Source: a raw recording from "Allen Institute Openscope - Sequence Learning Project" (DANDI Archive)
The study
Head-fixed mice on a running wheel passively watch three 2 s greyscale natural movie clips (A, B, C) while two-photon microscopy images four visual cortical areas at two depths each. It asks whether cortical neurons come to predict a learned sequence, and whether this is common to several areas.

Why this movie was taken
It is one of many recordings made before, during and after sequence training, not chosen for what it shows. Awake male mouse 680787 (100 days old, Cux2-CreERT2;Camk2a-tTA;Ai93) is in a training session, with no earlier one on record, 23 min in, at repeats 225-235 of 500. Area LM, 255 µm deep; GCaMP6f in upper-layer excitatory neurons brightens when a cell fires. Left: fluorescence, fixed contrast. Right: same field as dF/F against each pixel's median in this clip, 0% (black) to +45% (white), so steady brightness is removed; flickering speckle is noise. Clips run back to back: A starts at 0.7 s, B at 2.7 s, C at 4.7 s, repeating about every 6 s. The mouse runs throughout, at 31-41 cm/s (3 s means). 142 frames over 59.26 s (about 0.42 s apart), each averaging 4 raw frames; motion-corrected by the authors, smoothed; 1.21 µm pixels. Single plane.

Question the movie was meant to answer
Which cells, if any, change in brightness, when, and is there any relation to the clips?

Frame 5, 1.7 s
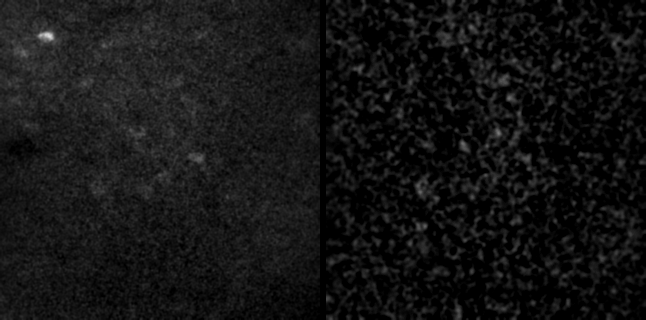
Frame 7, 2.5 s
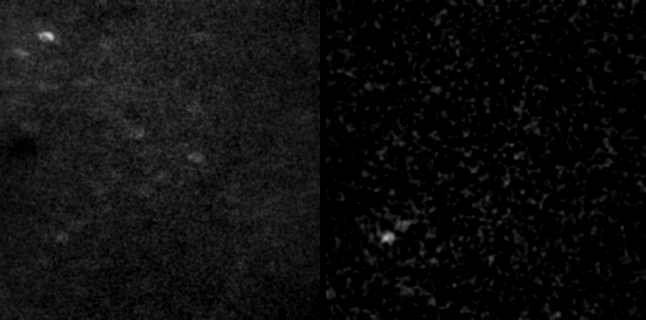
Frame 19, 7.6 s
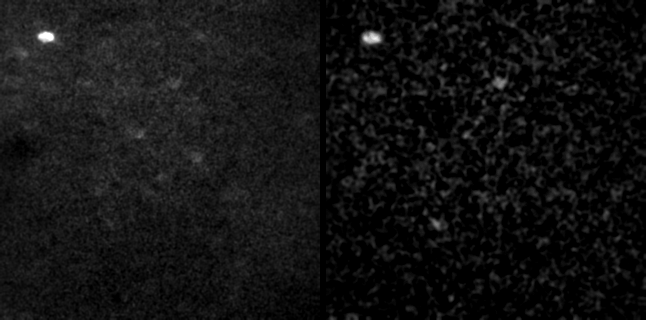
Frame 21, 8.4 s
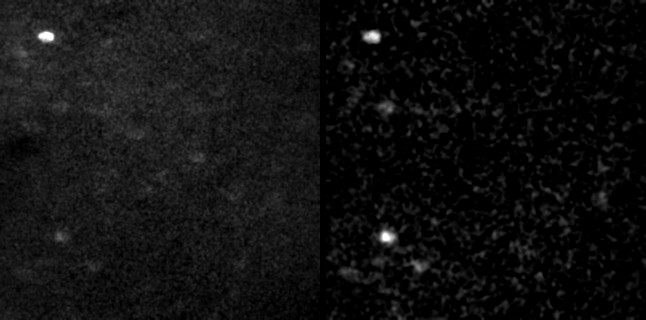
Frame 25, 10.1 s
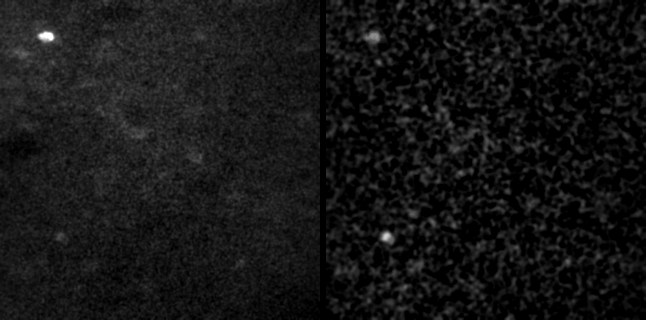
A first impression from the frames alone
Field-wide dF/F rises may be locked to the sequence: high in mid-to-late B and around A onset, low in late A. The notes treat the diffuse rises as isolated events. In the contact sheets the raised frames fall mostly in two phases. One is about 1-2 s into B (10.1, 21.9, 27.7, 46.7 s, and more mildly 28.6, 40.3, 52.1 s). The other is A's opening (37.0, 42.9, 48.8 s, three consecutive A onsets within about 0.2 s, and 1.7 s later in A). Late A is among the darkest phases (2.5, 8.4, 38.7, 50.4 s). Inference: the neuropil may carry a population response or input signal tied to the clips, including the sequence start, that single sparse somata do not show. The amplitude varies a lot, and only some frames were inspected here. Monitor light reaching the detector, or stimulus-linked eye or body movement shifting focus, could mimic it.

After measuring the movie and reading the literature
Background brain glow follows the repeating film clips
In one recording from a mouse's visual cortex, and one from a second mouse, the faint glow between bright nerve cells rises and falls by about 2% in step with a repeating 6 s film sequence, probably because pooled nerve fibres respond to the clips, with learning of the sequence neither needed nor excluded.

Not testable here: laser-off frames, eye position, z-drift, clip luminance, and a same-mouse comparison of fixed and random order in one running state. The cause is therefore inferred.

What is seen is firm for this movie. The diffuse glow outside masked somata is high as clip A opens, lowest about 1.9 s into A, and high again in mid B, with a further C peak. The swing is 2.2% of raw counts. Late A is low in 9 of 9 cycles, cycles resemble one another (r=0.61, p=0.0007), and all 16 sub-blocks dip. Display scaling, masking and averaging do not produce it: a tighter mask, the pixel median and the 8-bit panel give the same fold, and alternate frames still give 0.54 and 0.44. Some frames the reader named were weak; 8.4 s ranks 87th of 142.

It repeats in part. V1 of another mouse shows it strongly (r=0.88), making 2 of 4 fixed-order movies. The same mouse next day and a third mouse are not significant alone.

A response to the clips is the best reading, about 80%. In 2 of 2 random-order movies the glow depends on what is shown, grey included, and goes low during grey. It falls within A in 10 of 10 and 6 of 7 random showings, more than within the other stimuli (combined p=0.014; separately 0.058 and 0.076). Locked and unlocked parts scale alike with brightness, so monitor light is unlikely as the main cause, though a leak up to about a quarter is possible. Motion proxies leave r=0.59, but a fine-detail proxy is itself locked.

That learned order is not needed rests on one mouse. A model from random-order PM imaging, with no training session on record, predicts the main fold (r=0.81, p=0.018) and V1 (0.73, p=0.002), but not clearly the other two (p=0.052, 0.25). The same mouse's own random session predicts 0 of 4; its halves do not agree (r=-0.01), so it decides nothing. A small sequence-start component is not excluded.

The statement that somata do not show it is too strong: pooled somata give a similar fold (r=0.74).

The kind of result is known. Widefield pixels respond reliably to repeated movies, less in LM than V1 (PMC7366664), and V1 neuropil is more reliable than somata (PMC5519560). No paper from this dataset was found. What is new is a further case, in LM neuropil.

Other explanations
1. Monitor light reaching the detector as main cause: about 7%. Predicts equal added counts at every brightness. Uniform share of the locked part: 0.04 (95% CI -0.19 to 0.23) in main, 0.12 (-0.04 to 0.27) in V1, -0.19 and -0.21 in the random movies. A leak of up to about a quarter is not excluded. Against this dismissal: the vessel shadow also modulates, though about 19% of its pixels are clipped and it holds out-of-focus light; grey-transition timing was too noisy to help.

2. Stimulus-linked eye, body or focus movement: about 7%. In-plane shift proxies are not locked (0.06, -0.08), running is uncorrelated (r=0.10). But a fine-detail proxy is locked (0.44; 0.70 in V1) and correlates with the field (0.48, 0.53); removing all proxies leaves 0.59 (V1 0.80). Eye and z-drift untested.

3. Learned sequence-start signal adding to clip drive: about 6%. A onset is also the end of C. A's early level by predecessor in random order has 1-5 cases each and no consistent pattern. Neither supported nor excluded.

4. Blood-volume change: about 3%, by inference from speed.

5. Chance or frame selection: rejected for main and V1; not rejected for the other two fixed-order movies alone.

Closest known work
Nearest: PMC7366664 (passages opened). Widefield calcium imaging in mice: individual pixels respond reliably to repeated natural movies, more weakly in LM and PM than V1; the Fig. 1d caption describes a single-pixel trace over 20 repeats. Same: pooled cortical fluorescence locked to repeated movies; my one V1 movie is also more reliable than the LM ones. Differs: widefield, no A-B-C sequence.
PMC5519560 (passages opened): two-photon neuropil in layer 2/3 of V1 is visually driven and more reliable than somata. Differs: gratings, V1 only.
PMC8397750 (passages opened): repeated movie, sparse episodic somata in V1, neuropil subtracted.
PMC10849505 (passages opened): trained grating sequences in V1, somata, neuropil subtracted.
Left as new: only the case itself, neuropil in LM at 255 µm locked to these 2 s clips.

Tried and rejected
Phase-randomised surrogates: preserve the power under test. Vessel shadow as control: clipped and still modulated. First motion/focus proxies were driven by one bright soma, repeated with somata masked. Grey-transition kinetics: too noisy. Same mouse's random session as a test of order: not reproducible with itself. 'Single somata do not show it': not upheld; median soma r is 0.14, but 3 of 60 exceed 0.6, and the pooled soma fold resembles the field (r=0.74; V1 0.93, 16 of 60 above 0.6). Processing: linearisation, soma mask, 8-bit scaling and pixel averaging do not create the fold.

